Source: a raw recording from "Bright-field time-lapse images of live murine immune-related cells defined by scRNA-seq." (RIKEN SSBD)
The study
Single live mouse cells were filmed in bright field, then isolated by an automated cell picker and profiled by single-cell RNA sequencing, which gave each cell its type. One set covers three cell lines (T cell, leukemia, hematopoietic progenitor); the other covers primary blood CD4+ T, CD8+ T and B cells.

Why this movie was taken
It is one of many recordings in a collection pairing live-cell images with sequencing-defined types. This cell was typed as the T cell line; the three lines were probably imaged as a mixture (inferred from the file name). Greyscale transmitted light, Nikon Ti2-E, 20x objective, one focal plane, no fluorescent marker; brightness is optical contrast and depends on focus. 30 frames, 1 min apart, 0 to 29 min. No treatment or stimulus is recorded; medium, temperature and substrate are unknown. The field is a 32 x 32 µm crop, apparently re-centred on the cell in each frame (inferred), so travel across the dish cannot be read. Frames of 100 x 100 pixels were enlarged 4x (0.08 µm per pixel as shown), which adds no real detail; contrast is fixed, and no frames were dropped or averaged.

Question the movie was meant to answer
What do the outline, size and internal bright-field texture of a cell of this type look like, and do they change over 29 min?

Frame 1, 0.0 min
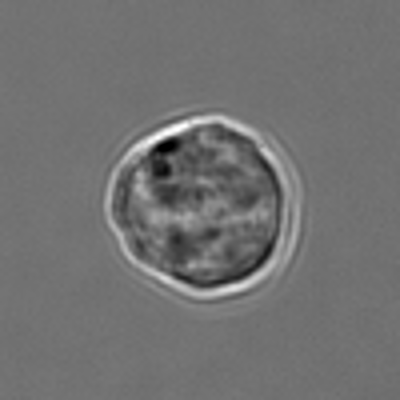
This is a single living mouse T cell, assigned to the T cell line by its own transcriptome after filming. A lymphocyte of this kind is built around a large nucleus, with a thin layer of cytoplasm holding mitochondria, vesicles and sometimes lipid droplets. A contractile actomyosin cortex under the membrane balances internal pressure. In other lymphocytes, local changes in cortical tension and actin assembly produce blebs, ruffles or a polarised front within minutes. With no stimulus recorded, the movie asks how much of the cell's outline, size and internal texture is stable and how much its baseline activity reshapes over half an hour.

At the start the cell is rounded and intact, about 14 to 15 µm across, which is large for a T cell and fits a growing, cycling line better than a small resting blood lymphocyte. Its cortex holds a nearly circular contour with a few blunt corners and flattened stretches, so tension is probably slightly uneven, but the cell shows no uropod or leading protrusion. One flank already has a second, fainter rim just outside the first, as expected if the cell is tilted or overhangs its focal outline there. Two compact, strongly refracting bodies sit together just beneath the membrane on the other side, possibly lipid droplets or dense vesicles. The remaining mottling mixes nucleus and cytoplasm in unlabelled contrast, so I cannot trace a nuclear edge or assign a cell-cycle stage.

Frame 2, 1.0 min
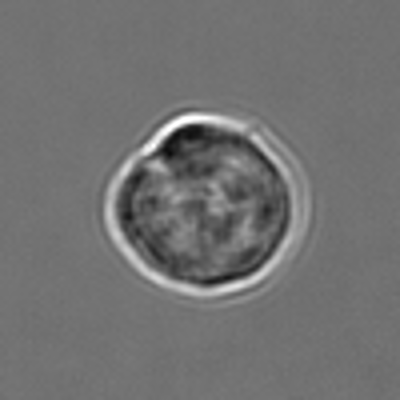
The T cell's cortex is no longer evenly rounded. Within one minute a shallow notch has appeared at the margin, close to where the two refracting bodies lay, and the membrane beside it now bows outward as a broad, low bulge. Probably actomyosin tightened locally at the notch while cytoplasm pushed into the neighbouring, more compliant stretch. Actin-driven ruffling could give the same contour, as could a loosely attached cell rolling so that an existing fold comes into profile. One interval cannot separate these.

The two bodies are no longer distinct; a dark, uneven crescent lines the bulge instead. They may have moved with the cytoplasm or left the focal plane, so calling them droplets or vesicles remains tentative. Much of the internal mottling has also rearranged, which fits organelle movement, rotation or a small focus change. Overall diameter is nearly unchanged, so the cell has altered its shape without evident swelling or shrinkage.

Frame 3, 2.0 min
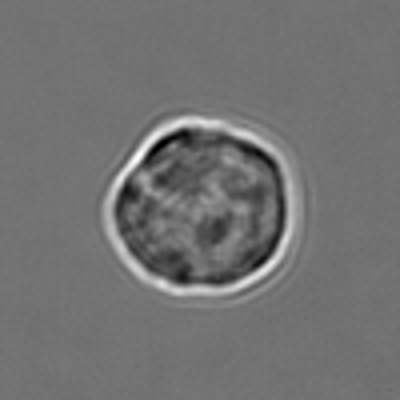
The T cell has largely smoothed out the notch within a minute, so that deformation was short-lived. The margin there is now a nearly straight, slightly concave slope, and the neighbouring bulge is lower. Cortical actin and myosin probably drew the bulge back, as happens when blebs retract in other cells, although a ruffle folding down would look similar. The cell is not simply returning to a circle: shallow dents now lie on the far side of the old bulge and at the opposite margin, suggesting that uneven tension shifts around the cortex.

A pale streak beneath the former notch persists close to its earlier place, which argues against a large roll but not a small turn. Deeper inside, a dark patch about 2 to 3 µm across stands out more clearly than before; it could be a nucleolus or clustered organelles, and slight refocusing could sharpen it. Cell diameter is nearly unchanged, and no sustained front or uropod has formed.

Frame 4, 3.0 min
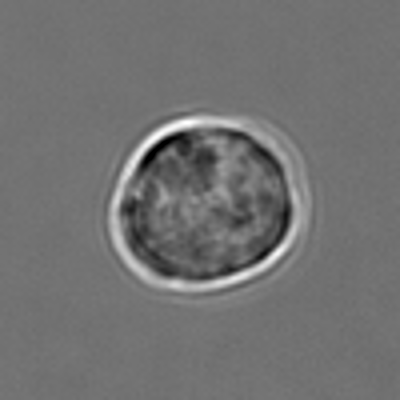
The T cell has relaxed its small dents into a smoother, slightly oval outline, so the uneven cortical tension inferred earlier was short-lived at the surface. The old notch site is now gently convex, and the dent at the opposite margin has filled out. This fits actomyosin tension evening out while internal pressure rounds the membrane. The cell is still asymmetric: one flank has flattened, and beside it the edge is broad and faint, as if doubled. A doubled edge stood along this same flank at 0 and 1 min, so it is probably a standing overhang or tilt of the cell coming back into view, though a thin membrane fold would look similar.

Inside, the deep dark patch has broken into smaller, irregular patches, and another has appeared nearer the margin. This rapid change weakens the idea of a single stable nucleolus, unless the cell turned or the focus shifted. The pale streak persists just under the membrane for a third minute, slightly displaced, still interrupting the dark layer, so the old notch site keeps an internal trace and a small turn remains plausible. Overall size is nearly unchanged.

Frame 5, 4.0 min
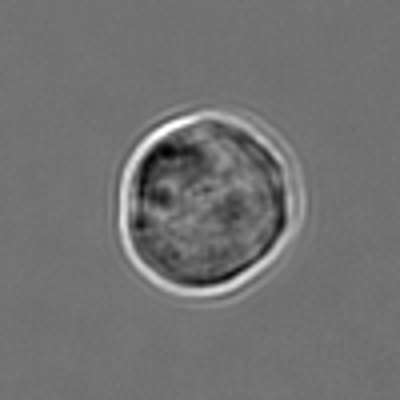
The T cell has drawn in along its former long axis by about 1.3 µm and lengthened across it by about 0.9 µm, losing the oval shape without a clear change in projected size. That exchange fits a cortex redistributing tension around a nearly constant volume, though a slight roll of an uneven cell would look similar. The flank with the doubled edge now forms a straight facet between two blunt corners, and the faint outer rim still extends beyond it. Because this flank has carried a second rim in most frames since 0 min, the rim is better explained by the cell's edge lying at two heights, from tilt or overhang, than by a fresh bleb; a shallow fold is not excluded.

On the opposite side, the dark crescent has become beaded and lies deeper from the membrane, and a dark body about 1.5 µm across with a pale surround now sits where the pale streak was. Organelles have probably shifted or come into focus there. A thin arc inside the faceted flank could be nuclear edge or folded cortex.

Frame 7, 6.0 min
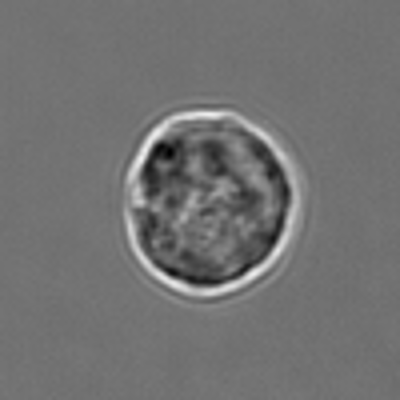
The T cell has shifted its surface activity to a neighbouring stretch of cortex instead of settling into one polarised front. The faceted flank rounded out first, while its faint outer rim was still visible at 5 min; by 6 min that rim has largely gone. A flat-topped low cap between two blunt corners now occupies the adjacent margin. Dark material that lay against the membrane there a minute ago is separated from it by a paler zone crossed by thin arcs. This would fit a shallow bleb, where membrane lifts off and the old cortex stays behind as an arc that excludes organelles. A ruffle or a fold turned into profile is equally possible.

On the side of the old dark crescent, the pale gap that interrupted the dark layer from 1 to 3 min had reopened by 5 min and now reaches the membrane as a small, bright spot, perhaps a vesicle or an infolding. Its return close to the first notch suggests that the cortex there never fully recovered. Organelles have regrouped into separate clumps beside it, and overall size is nearly unchanged.

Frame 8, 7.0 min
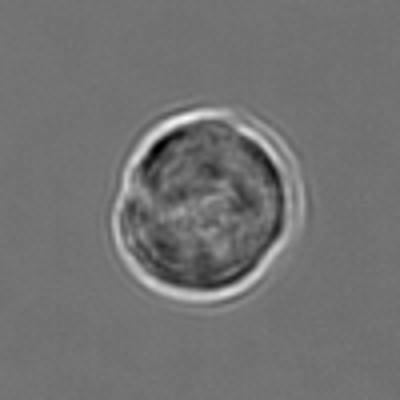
The T cell is deforming at two places on its cortex at once, with no single front. Where the small bright spot met the membrane, the margin is now indented, and a pale band runs inward from it. That favours an infolding over a vesicle. Beside this notch the cell bulges outward, and dark material lies close to its membrane, so organelles or cytoplasm probably filled it. Thin arcs parallel to the bulge's edge could be old cortex or folded membrane, though defocus fringes can look similar.

On the roughly opposite flank, the thin, pale outer rim is back after a minute's absence, ending at a shallow dent. The dent is a real change of outline, but the rim has now come and gone in the same form on the same flank, which fits an overhanging edge seen at changing height at least as well as a renewed bleb or fold. The flat-topped cap has lost its corners but still projects. The outline is about 1 µm wider across the notch-side bulge and the opposite flank, which does not establish swelling. The finer, flatter inner texture may reflect turning or refocusing as well as organelle movement.

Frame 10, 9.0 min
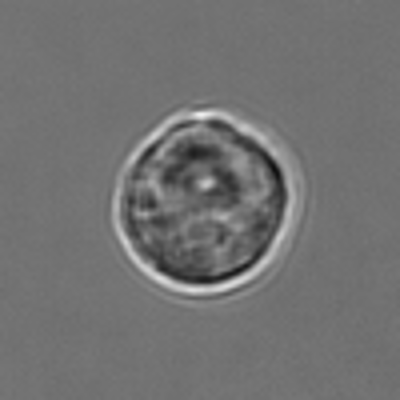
The T cell has resolved its notch, while a low protrusion on the adjoining cortex has changed shape, so activity continues without a lasting front. By 8 min the notch and part of the neighbouring bulge had become a pale pocket bounded by a faint outer membrane, with dark material held back on both sides. By 9 min dark material has re-entered, and the margin is smooth. Membrane lifting from the cortex, then refilling or retracting, would explain this, though rolling could too. The clear pocket makes my earlier reading of a simple infolding less secure. It formed at a site marked by a notch or pale gap in most frames since 1 min, so this stretch of cortex seems weaker than its neighbours.

The low cap between two straightened flanks is not new: a blunt corner stood in its place at 8 min, near the flat-topped cap seen at 6 min. A thin dark arc beneath it could be old cortex or a fold. On the opposite flank the pale rim has weakened and its dent has smoothed.

Deeper inside, a bright spot about 1 µm across sits within a dark horseshoe. It could be a vesicle or lipid droplet amid organelles, but refocusing may have revealed it. Size is nearly unchanged.

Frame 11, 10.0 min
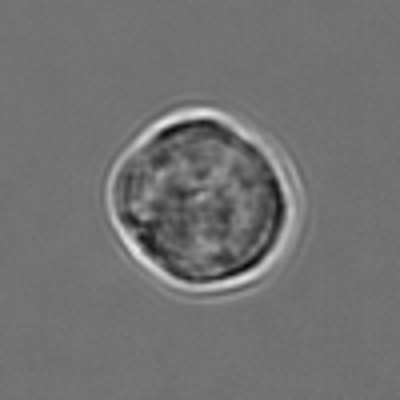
The T cell has kept its low cap for another minute and pushed out a second, broader bulge about a quarter of the way around the cortex, making its outline angular. The flanks beside the new bulge have straightened, one dipping slightly inward, as expected if stiffer cortex confines pressure-driven outflow to a softer stretch. The bulge is pale, with several thin arcs parallel to its membrane, and dark clumps are gathered along the straight flank at its base. This fits a shallow bleb that organelles have not yet filled, although a fold or defocus fringes could produce similar arcs.

The cap now has a continuous dark band beneath its edge, so cytoplasm may have filled it. Opposite the bulge, the faint outer rim has sharpened again, suggesting recurrent membrane activity or a tilted edge.

The bright central spot has shrunk to a faint streak and its dark horseshoe has dispersed, which makes a stable droplet seen in constant focus unlikely. The cell is slightly wider across the bulge, without clear swelling.

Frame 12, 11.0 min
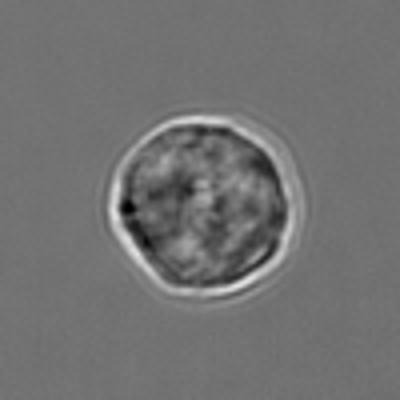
The T cell has partly drawn in both of its protrusions within a minute, so neither is growing into a front. The broad bulge is only slightly lower, but its parallel arcs are gone, and mottled material with a thin dark line now lies just inside the membrane. This supports a shallow bleb that refilled as cortical actomyosin reassembled, though a fold rolling out of profile is not excluded. The cap has flattened into a short facet, and the dip between the two has filled out.

The straight flank at the bulge's base persists, so that stretch of cortex is probably still stiff or taut. The dark clumps along it have thinned into a band ending in a very dark spot about 1 µm across at the corner, perhaps a packed organelle or pinched membrane.

Near the centre, the streak left by the earlier bright spot is now a pair of short bright bars; a small inclusion could do this, but so could a rounded cell focusing light like a lens. Across the cell, a pale arc seen a minute ago is a shorter, brighter streak beneath a flattened margin, possibly a new fold or cleft. The faint outer rim remains, and overall size is nearly unchanged.

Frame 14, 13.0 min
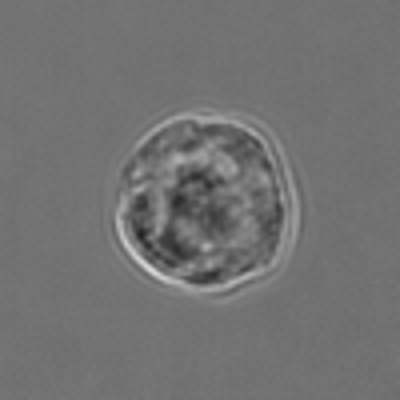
The T cell has released its straight, apparently stiff flank and is now indenting at several other places, so the tension pattern inferred earlier lasted only minutes. The flank was still fairly straight at 12 min, while a pale gap opened in the dark layer under the neighbouring margin. By 13 min the flank bows outward, bordered by a shallow notch from which a bright streak runs inward. A pale, curved band separates the dark material in this lobe from the interior. Cytoplasm has probably pushed into a softened stretch of cortex, with the band marking a membrane fold or cleft; a nuclear edge is also possible.

Across the cell, the bright streak faded by 12 min and the flattened margin there is now dented, beside the persistent pale outer rim. Another small nick has appeared between these sites. The very dark corner spot spread into a beaded band at 12 min and is now only a grey patch within the lobe. The margin is markedly thinner and fainter around the whole cell, its contrast about one third lower than a minute ago, so a change of height, focus or orientation probably dims the organelles too and may account for the regrouped central texture. Size is nearly unchanged.

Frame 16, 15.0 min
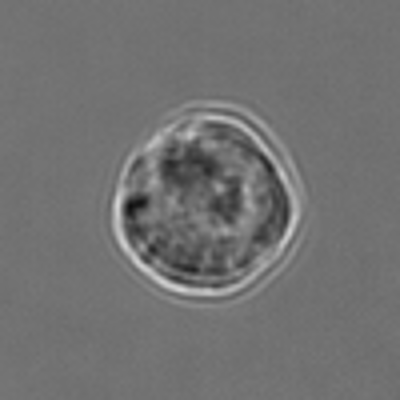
The T cell has refilled the notch beside its new lobe and moved its deformation to the adjoining cortex, again without building a front. By 14 min the lobe had merged into a smooth margin and the dent across the cell had filled out, as expected if tension evened out there. The small nick had meanwhile deepened into a pale cleft, beside a straightened flank. By 15 min that flank has a faint, pale, uneven edge with dark material held back from it. Membrane there is probably folding or lifting from the cortex. A blunt corner now projects on the opposite side.

Under the former lobe, very dark clumps stood out again by 14 min, close to where the dark spot and band lay at 11 and 12 min, and by 15 min they have reduced to one body about 1.5 to 2 µm across. The return to the same stretch of cortex suggests a group of organelles that dimmed and came back into focus rather than a new cluster, though identity cannot be followed through 13 min. The outer rim now follows most of the contour, which favours a tilted or defocused edge over a local bleb. Size is nearly unchanged.

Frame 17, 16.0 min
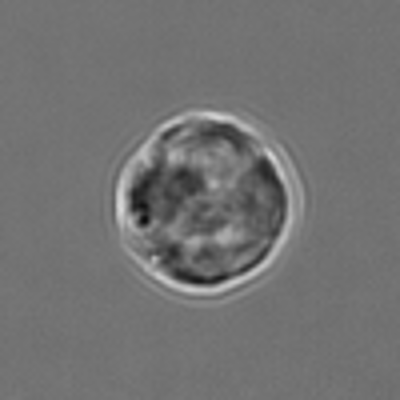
The T cell has drawn in its blunt corner within a minute, while a new pale pocket has formed across the cell, just past the very dark body. The margin over this pocket is thin, faint and nearly straight, with little dark material beneath it and a small bright spot at its far end. Membrane has probably lifted off the cortex there or folded before organelles could fill the space, as in the clear pocket at 8 min; a roll or local defocus would look similar.

On the neighbouring flank, the pale, uneven edge has narrowed to a shallow dent and dark material has returned beside it, which fits refilling or retraction. The dark body has extended into a beaded cluster along the membrane, suggesting several grouped organelles rather than one. Elsewhere the peripheral dark layer has broken at one site and thickened at others, and the central patches have regrouped, so turning or refocusing probably contributes. Size is nearly unchanged.

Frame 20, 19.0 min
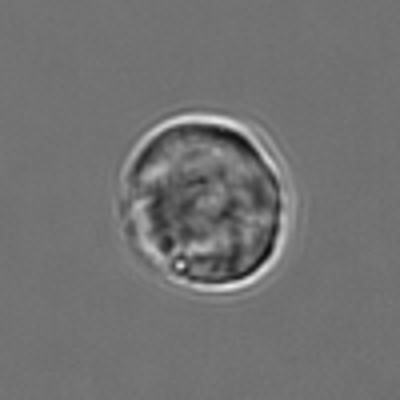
The T cell has refilled the clear pocket, blistered beside it and, in nearly the same place, lifted its membrane again, so this side stays active without becoming a front. By 17 min dark material had returned to the pocket's margin, while pale streaks cut in just beside it. On the adjoining stretch a faint membrane blister then stood about 1 µm outside the pale rim and 2 µm outside the dark organelle crescent. By 18 min fine granular cytoplasm filled this whole region out to a blunt corner. By 19 min a pale band separates the dark interior from a thin, faint outer membrane there. This fits a bleb that refilled before a new one detached, or repeated folding; a turn could bring similar folds into profile.

The beaded organelle cluster merged into that dark crescent, then lay 2 to 3 µm inside the membrane as a diffuse patch, and has now largely dispersed. A round bright body with a dark rim, about 1 µm across, sits at the new bleb's edge, perhaps a vesicle, droplet or small membrane bubble. A bright spot lay nearby at 16 min, but continuity is unproven. The opposite flank has straightened, and the cell is slightly narrower, without clear volume loss.

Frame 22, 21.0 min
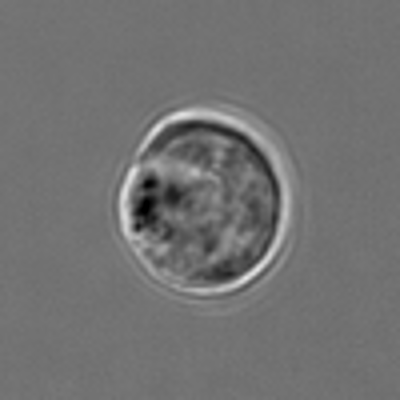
The T cell has refilled the detached-looking margin and started a new bulge on the adjoining cortex, so this side remains active. By 20 min granular cytoplasm lay outside the pale band, which had become an arc around a dark inner patch. By 21 min the margin is firm and convex, with very dark clumps where the arc had been. Organelles probably flowed outward into the refilled bleb. Part of the inner patch stays in place, so the clumps may instead have come into focus or turned into view.

A shallow notch separates this lobe from a smooth, low cap. Beneath its membrane lies an even crescent about 1 to 2 µm deep, bounded inside by a pale arc. That suggests organelle-poor cytoplasm in a fresh bleb, although a fold is possible. Across the cell, a blunt corner rose at 20 min and rounded out within a minute. The bright body vanished by 20 min, leaving its identity unresolved. Overall size is nearly unchanged.

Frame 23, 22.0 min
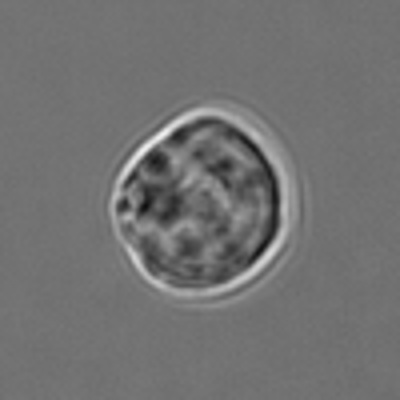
The T cell has redrawn its smooth cap within a minute: the cap's near side was pulled in, while its far shoulder rose into a blunt corner, and the adjoining lobe was pushed outward into a second corner on the side that has been active since 16 min. The notch between them is gone, replaced by a taut, nearly straight flank, as expected if contracting cortex there drives cytoplasm to both ends. The even crescent under the cap has broken up, and dark clumps, one about 1.5 to 2 µm across, now lie near that flank. This fits a fresh bleb whose cortex reassembled and contracted as organelles re-entered, although a fold rolling out of profile is still possible.

At the lobe's corner, a small dark body sits against the membrane, separated by a pale, pocketed gap from darker material deeper in. The membrane has probably advanced ahead of most organelles, with the margin dipping slightly on its far side. The coarser clumps throughout the interior suggest that turning or refocusing contributes. The cell is slightly larger across both corners, without clear swelling.

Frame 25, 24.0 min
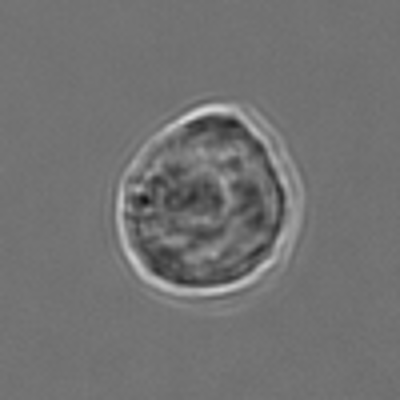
The T cell has drawn in the corner on its active side over two minutes but kept the other corner, raised from the former cap at 22 min and now sharper, so the longer-active side still did not become a front. At 23 min the active-side corner was already blunter, with a small dark body still near the membrane. By 24 min the margin is smoothly convex and a compact dark body lies 1 to 2 µm inside it. This fits cortical contraction and refilling, with an organelle displaced inward, although it could be the second dark body seen deeper at 22 min.

The surviving corner has now projected for three consecutive frames, longer than a typical bleb cycle, so its cortex may have been rebuilt around it. Across the cell, a faint arc stood off a flattened margin at 23 min. By 24 min a thin, pale outer membrane spans the flank from the surviving corner to a shallow notch, while the dark layer beneath has thinned. A shallow bleb or fold could have formed, but an outer rim has recurred on this flank throughout, so a tilted edge is at least as likely.

The coarse clumps dispersed within the first minute, too quickly to exclude refocusing. A pale arc near the centre persists, perhaps a nuclear edge or fold. Overall size is nearly unchanged.

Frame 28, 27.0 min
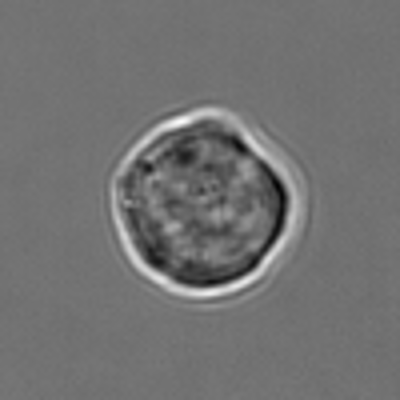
The T cell has returned its surface activity to the long-active side, lifting and refilling membrane there, while the corner on neighbouring cortex has persisted and become a cap. At 25 min dark clumps had gathered beside a bright spot on the active side, with a thin, faint margin alongside. By 26 min a pale pocket separated them from a faint outer membrane, and by 27 min the margin was firm, with granular material and a small dark body close to it. A shallow bleb probably detached and refilled within two minutes, though folding or a turn could contribute.

On the opposite flank, the notch smoothed by 25 min and a dark layer thickened along the membrane, consistent with refilling. The corner beside that flank has stood in every frame since 22 min; it is now a pale cap between two dips, its dark layer about 1 µm inside, suggesting membrane advancing ahead of organelles. Five minutes is long for a single bleb, so a bleb renewed at one site or an actin-supported fold is possible.

The central pale arc faded by 27 min, weakening my nuclear-edge reading, although refocusing could hide it. Overall size is nearly unchanged.

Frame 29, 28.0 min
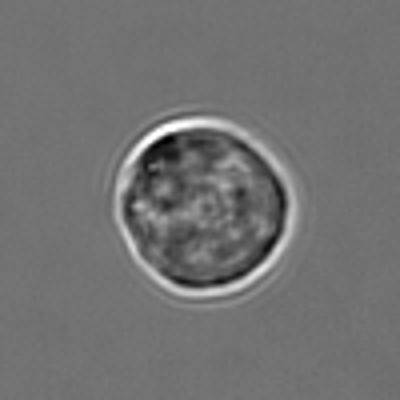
The T cell has pulled in its pale cap within a minute and rounded up, so even this protrusion, which had stood as a corner or cap since 22 min, did not become a front. Both dips beside the cap have filled out, and a thin dark layer again follows the membrane there. Reassembled cortical actomyosin probably drew the cap back as cytoplasm refilled it, although a fold turning out of profile would look similar. The cell is about 0.5 to 1 µm shorter across the former cap, which retraction can explain without volume loss.

Very dark clumps now press against the membrane between the old cap and the long-active side, where separate dark bodies lay deeper a minute ago. Organelles have probably gathered there, perhaps displaced by the contraction. Just beyond them, a short stretch of margin is broad and faint, possibly a new shallow lift or fold. A bright spot persists nearby, arguing against a large roll, but the coarser central texture still allows refocusing or a small turn.

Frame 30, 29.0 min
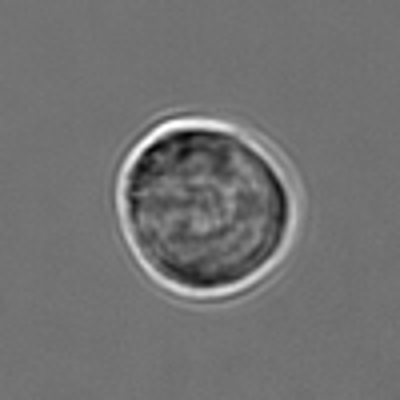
The T cell has firmed up the broad, faint margin on its long-active side within a minute, while the flank across from it has become less settled. Dark material now lines the healed margin, and the very dark clumps beside it have spread into a thinner, beaded layer, consistent with a shallow bleb refilling as organelles redistribute. The nearby bright spot is reduced to a faint streak at the membrane. On the opposite side, one flank has straightened under a stronger pale outer rim, and thin arcs run parallel to the adjoining margin. A new shallow lift or fold is possible, but this flank has carried such a rim on and off since 0 min, and the finer, ring-like central texture suggests that refocusing or a small turn contributes.

Over 29 minutes, the cell kept its size and rounded form while small deformations came and went. Most shapes lasted one to three minutes, but a pale gap at one cortical site recurred from 1 to 8 min, and a protrusion beside it persisted from 6 to 10 and again from 22 to 27 min. This probably reflects baseline cortical activity concentrated on one side, without lasting polarity. The internal texture changed too quickly to identify a nucleus, although dark organelle-like material lay repeatedly near the active side.

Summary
This T cell, about 14 to 15 µm across, behaves like a pressurised body held by a contractile cortex. Where the cortex weakens or detaches, membrane can bulge. Cytoplasm then fills the space, and reassembled actomyosin can pull it back. No label shows these molecules, so the mechanism is inferred from other cells, in which a bleb expands for about 10 to 30 s and is retracted over 1 to 2 min (PMC4632591). At one frame a minute, most blebs would be caught while refilling or retracting.

A notch and bulge appeared at 1 min and had largely smoothed by 2 min, but a pale gap in the dark layer beneath recurred at nearly the same site until 8 min, when a pale pocket opened; it had refilled by 9 min. A broad bulge at 10 min was slightly lower by 11 min. A notched lobe formed at 13 min and merged into the margin by 14 min. From 16 to 27 min, the same side repeatedly lifted and refilled, with a blister at 17 min, a lobe at 21 min and a blunt corner at 22 min. On adjoining cortex a low protrusion stood from 6 to 10 min, and another, raised from a cap, from 22 to 27 min before it was drawn in by 28 min. By 29 min the cell was again rounded. No uropod, lasting front or division appeared. A faint second rim on the opposite flank recurred from the first frame onward, so it more likely shows a tilted or overhanging edge than repeated blebs. Folding, rolling or refocusing could explain some individual changes.

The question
The movie answers the question partly. The outline is rounded, with shallow dents, corners and low bulges. Most shapes last one to three minutes, and the longest protrusions about five; 0, 6, 13, 21 and 29 min show the range. Size is stable: projected area varies by about 3% (standard deviation) and width by 1 to 1.5 µm with protrusions, although one focal plane cannot give volume. Internal texture is mottled and changes strongly. After allowing for rotation, frames one minute apart resemble each other (correlation about 0.47) little more than frames 12 min apart (0.35). A quiet leukemia cell on another plate of the collection stays at 0.98, so such imaging can hold a static texture; the change here is probably largely the cell moving, turning or changing height. A sudden loss of margin contrast at 13 min shows that focus or height also matters. Texture is therefore the weakest answer. One cell cannot show what is typical: in three other cells of the T cell line the outline moved by about 0.4 to 0.5 µm per minute, against 0.24 here, and all three made larger or more distinct protrusions.

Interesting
1. The cell may have a persistent hotspot of cortical activity. Gaps, notches, pockets or lobes returned to roughly the same side at 1 to 3, 5 to 8, 10, 13 and 16 to 27 min. The outline moved only modestly more there (about 0.27 µm per minute, against 0.19 on the steadiest flank). This could mean locally weak membrane–cortex attachment, hidden polarity, or a tilt that shows this side best. In *Dictyostelium*, blebs favour concave membrane (PMC5532237), and the notch at 7 min did precede the pocket at 8 min. Confidence is low to moderate, because rotation could not be tracked. Live F-actin and fluorescent ezrin, phospho-ERM staining after fixation, and a surface bead to track rotation would test it.

2. Pale pockets seem to exclude organelles before refilling, as at 8 to 9 min, 17 to 18 min and 26 to 27 min, which suggests blebs rather than ruffles. Another cell of this line pushes out a clear, organelle-poor bulge about 6 µm long, so the line can make bleb-like protrusions. Confidence is moderate. Membrane and actin dyes at one-second intervals, with blebbistatin, could separate them. An Arp2/3 inhibitor should remove ruffles, but it may add blebs, since partial Arp2/3 loss triggers blebbing in primary T cells (PMC7028084).

3. Very dark bodies recur near the active side: beside the gap at 0 to 8 min, in one sector from 11 to 17 min (dim at 13 min), and again at 21 min. They could be mitochondria, lipid droplets or lysosomes clustered near a centrosome, or simply folds in focus. Confidence is low. Organelle and centrosome markers with z-stacks would tell.

